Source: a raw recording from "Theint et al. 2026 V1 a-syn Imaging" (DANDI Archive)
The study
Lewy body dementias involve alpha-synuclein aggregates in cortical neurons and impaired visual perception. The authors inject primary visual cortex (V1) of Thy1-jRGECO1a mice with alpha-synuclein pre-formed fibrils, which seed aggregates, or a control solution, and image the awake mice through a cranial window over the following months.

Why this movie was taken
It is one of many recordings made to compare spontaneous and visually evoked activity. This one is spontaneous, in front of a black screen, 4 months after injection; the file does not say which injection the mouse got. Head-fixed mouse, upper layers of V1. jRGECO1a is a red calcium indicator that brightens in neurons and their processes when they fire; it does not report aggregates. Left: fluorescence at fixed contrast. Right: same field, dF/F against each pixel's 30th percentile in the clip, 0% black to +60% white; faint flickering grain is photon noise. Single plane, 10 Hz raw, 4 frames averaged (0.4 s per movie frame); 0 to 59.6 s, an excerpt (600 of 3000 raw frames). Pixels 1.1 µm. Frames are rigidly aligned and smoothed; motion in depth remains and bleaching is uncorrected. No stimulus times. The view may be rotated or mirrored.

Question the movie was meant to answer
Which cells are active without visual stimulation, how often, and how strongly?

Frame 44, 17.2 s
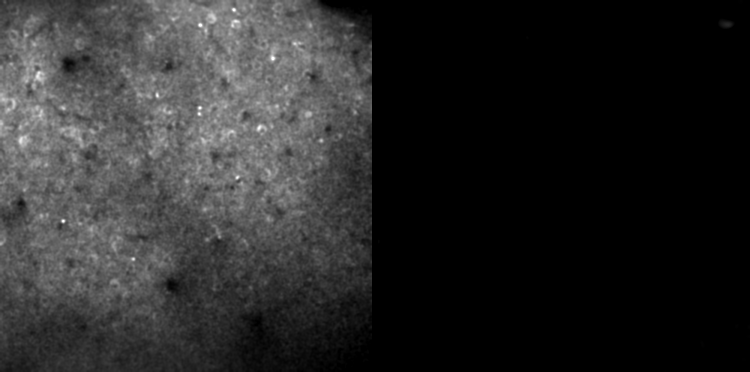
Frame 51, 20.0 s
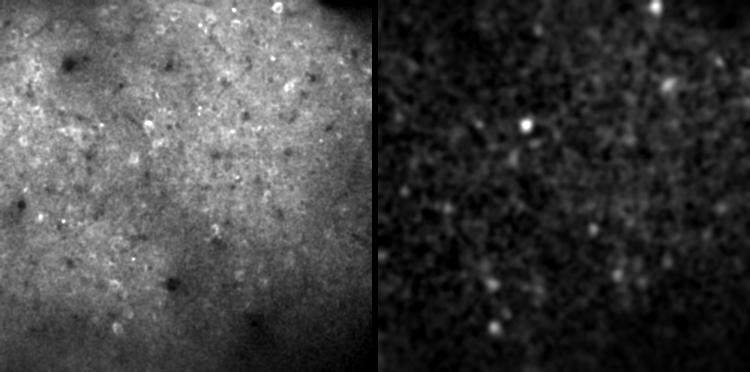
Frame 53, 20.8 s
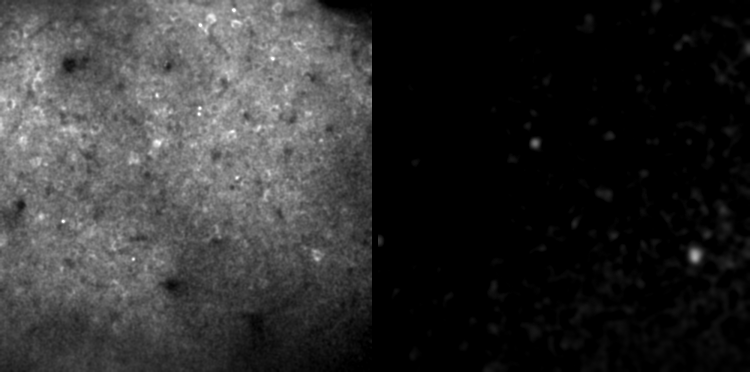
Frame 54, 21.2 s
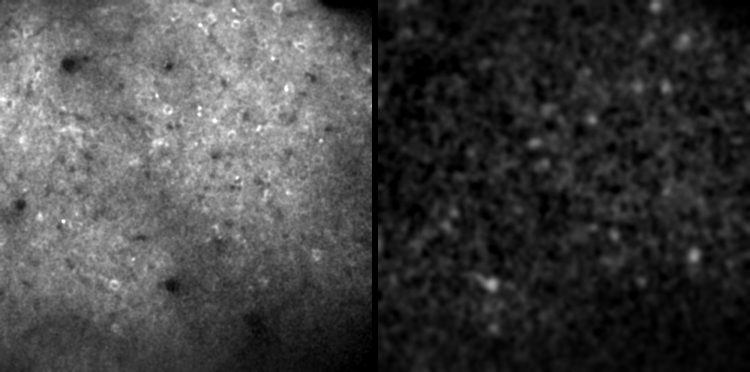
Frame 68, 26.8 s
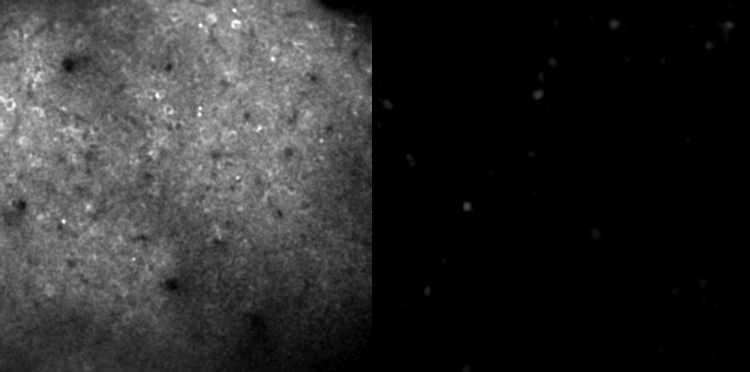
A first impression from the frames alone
The lapses show that the supposedly quiet neuropil carries substantial ongoing calcium. At 17.2 and 42.0 s nearly every pixel falls below its own 30th percentile, by 13–14% on average, while the compact spots stay bright. The notes read this as lost synaptic drive. If so, at least that share of resting neuropil light depends on activity, and the ordinary baseline is already an active state. The dF/F values would then be lower bounds, and any comparison of groups would depend on how often lapses occur. Haemodynamic changes or a small axial shift that spares compact spots are alternatives; the roughly 10–16 s spacing also overlaps slow vasomotion and arousal rhythms.

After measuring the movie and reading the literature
Cortex's resting glow dims when activity pauses
In one awake mouse's visual cortex the diffuse calcium glow fell by about 15% in three brief dips, while small steady specks did not dim and few cells started firing, so part of the "resting" glow probably comes from ongoing nerve activity.

The diffuse light between labelled neurons is usually treated as background. In this recording it falls abruptly and briefly. At 2.4, 17.2 and 42.0 s field brightness drops 14-16% below its median, against a usual scatter of 3.2%, and over 99% of pixels lie below their own 30th percentile. Five milder troughs form a continuum with these.

No LFP, pupil record or separate inert dye exists, so the cause is untested. What can be tested is whether light or calcium was lost. Steady compact spots serve as a reference. They are plausibly the non-responsive lysosomal deposits described for jRGECO1a, though that is inferred. In 6 of 8 troughs, including all three deep ones, their amplitude above the surround did not fall with the field; in frames 142 and 146 equal light loss is not excluded. Raw spot cores fall a little, since surround light mixes in. An additive light step is argued against by slopes of 0.83-0.85 where ordinary frames give 1.00 +- 0.02. Focus was normal in the deep lapses.

Cells were quieter. A dimmer image alone hides onsets, halving the count in a simulated 14% dim. Even against a depth-matched null, 3 onsets in 8 troughs is few (10.8 expected, p=0.005).

Replication is limited. The same mouse at the same age gives 4 of 6 troughs by spots and 1 onset against 6.2 (p=0.026). The grating movie has an onset deficit (p=0.030) but no usable spots; mouse 285 is suggestive (0 against 3.0, p=0.069) with the same gap; mouse 627 has one shallow dip with steady spots and no onset deficit, and a second movie with none. Nothing here supports a claim beyond mouse 693.

Processing cannot easily produce this. Raw frames were not available. Averaging four frames could turn one dark frame into a dip, but spots would dim too. Rigid alignment moves pixels without changing field brightness, no frames repeat, and the black right panel is a display floor that was not used. The percentage does depend on the subtracted dark offset, and a one-minute excerpt gives no reliable rate.

So part of the ordinary baseline is probably active and dF/F understated. The warning that lapses would distort group comparisons fails for percentile baselines: the 30th percentile moves by 0.6-0.9%.

Neuropil tracking Up and Down states is known under anaesthesia (PMC9950142). New here is only the awake case with an internal static reference. The source paper could not be read.

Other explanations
Laser, detector gain, or one dark raw frame among the four averaged (5% for the deep lapses): predicts spots falling with the field. For: frames 142, 146 (main) and 23, 101 (other6) cannot exclude it; raw spot cores fall 3-8%. Against: 11 of 15 testable troughs, including 3 of 3 deep ones; onset deficit beyond matched dimming.
Additive light or offset step (3%): leaves spot amplitude unchanged, so spots alone do not test it. Against: dip-on-baseline slopes 0.827-0.851 in the deep lapses, where an additive step predicts 1.00; ordinary frames give 1.000 +- 0.019.
Axial shift (6%): match to the mean image normal in 3 of 3 deep lapses; worst-matching frames (92, 96, 97) are not lapses. Not excluded in other4 and other5 (-2.2, -2.6 SD at the deepest frame).
Haemodynamic occlusion (4%): would dim spots too; calcium-free GFP changes were about 1% in V1 population averages.
Spots not inert (7%): selected for constancy, identity inferred. For: their amplitude moves opposite to the field (-6 to -9% in bright frames, +10 to +14% in lapses for the 6 steadiest). Displaced surround light explains that sign.
Tail of ordinary fluctuations: partly true, the 8 troughs form a continuum; this changes the word "lapse", not the calcium reading.

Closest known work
Nearest, opened in passages: PMC9950142, simultaneous LFP and two-photon neuropil calcium in Thy1-GCaMP6f mice; neuropil tracks LFP and Up/Down states. Same: neuropil falls in network silence. Differs: isoflurane, somatosensory cortex, no inert reference or baseline share; awake work left for the future. Left as new: awake V1 dips with a within-image static reference and a size for the lost resting light, in one mouse.
PMC5519560 (opened passages): V1 neuropil coherent over at least 200 µm, also in quiet waking; cites Kerr 2005. Differs: evoked and noise correlations.
PMC4846379, PMC6181368 (opened passages): non-responsive lysosomal jRGECO1a; not used as a control for dips.
PMC12119086 (opened passages): haemodynamic occlusion in two-photon GFP imaging; a rival, with smaller signals.
PMC8632658, PMC12632314, PMC4686423 (abstracts only): two-photon with LFP, and induced ON/OFF or slow-wave activity in wakefulness.

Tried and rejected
Cell silence as first measured (p=0.007 circular shift) was too generous: a fake 14% dim alone halves the onset count (1.95 to 0.99). It was replaced by the depth-matched null, which main, other6 and other4 pass, other5 narrowly misses and other3 does not pass.
Circularity of troughs with cell light: rejected for main, neuropil-only troughs are the same.
Repeated frames: none in any movie. Contrast clipping: about 0.5%.
Travelling recovery: maps agree for frames 45 and 69 (0.80), not for 107 or 8 (0.08-0.37); random pairs have SD 0.25; not claimed.
Dip maps agree with each other (0.49-0.73): a stable spatial pattern whose cause is unresolved.
Onset rebound: p=0.034 in main, 0.94 in other6, and recovery from dimming would inflate it; not claimed.
Pooled spot test in other6 is inconclusive (-4.2%, CI -15.5 to 5.9, field -12.5%), other2 -1.7% (CI -5.7 to 2.1, field -6.5%). The relaxed spots in other5 fell 24.6% with a 19.3% dim, as light loss or defocus predicts, but they are not static.
TTX literature search returned nothing relevant.

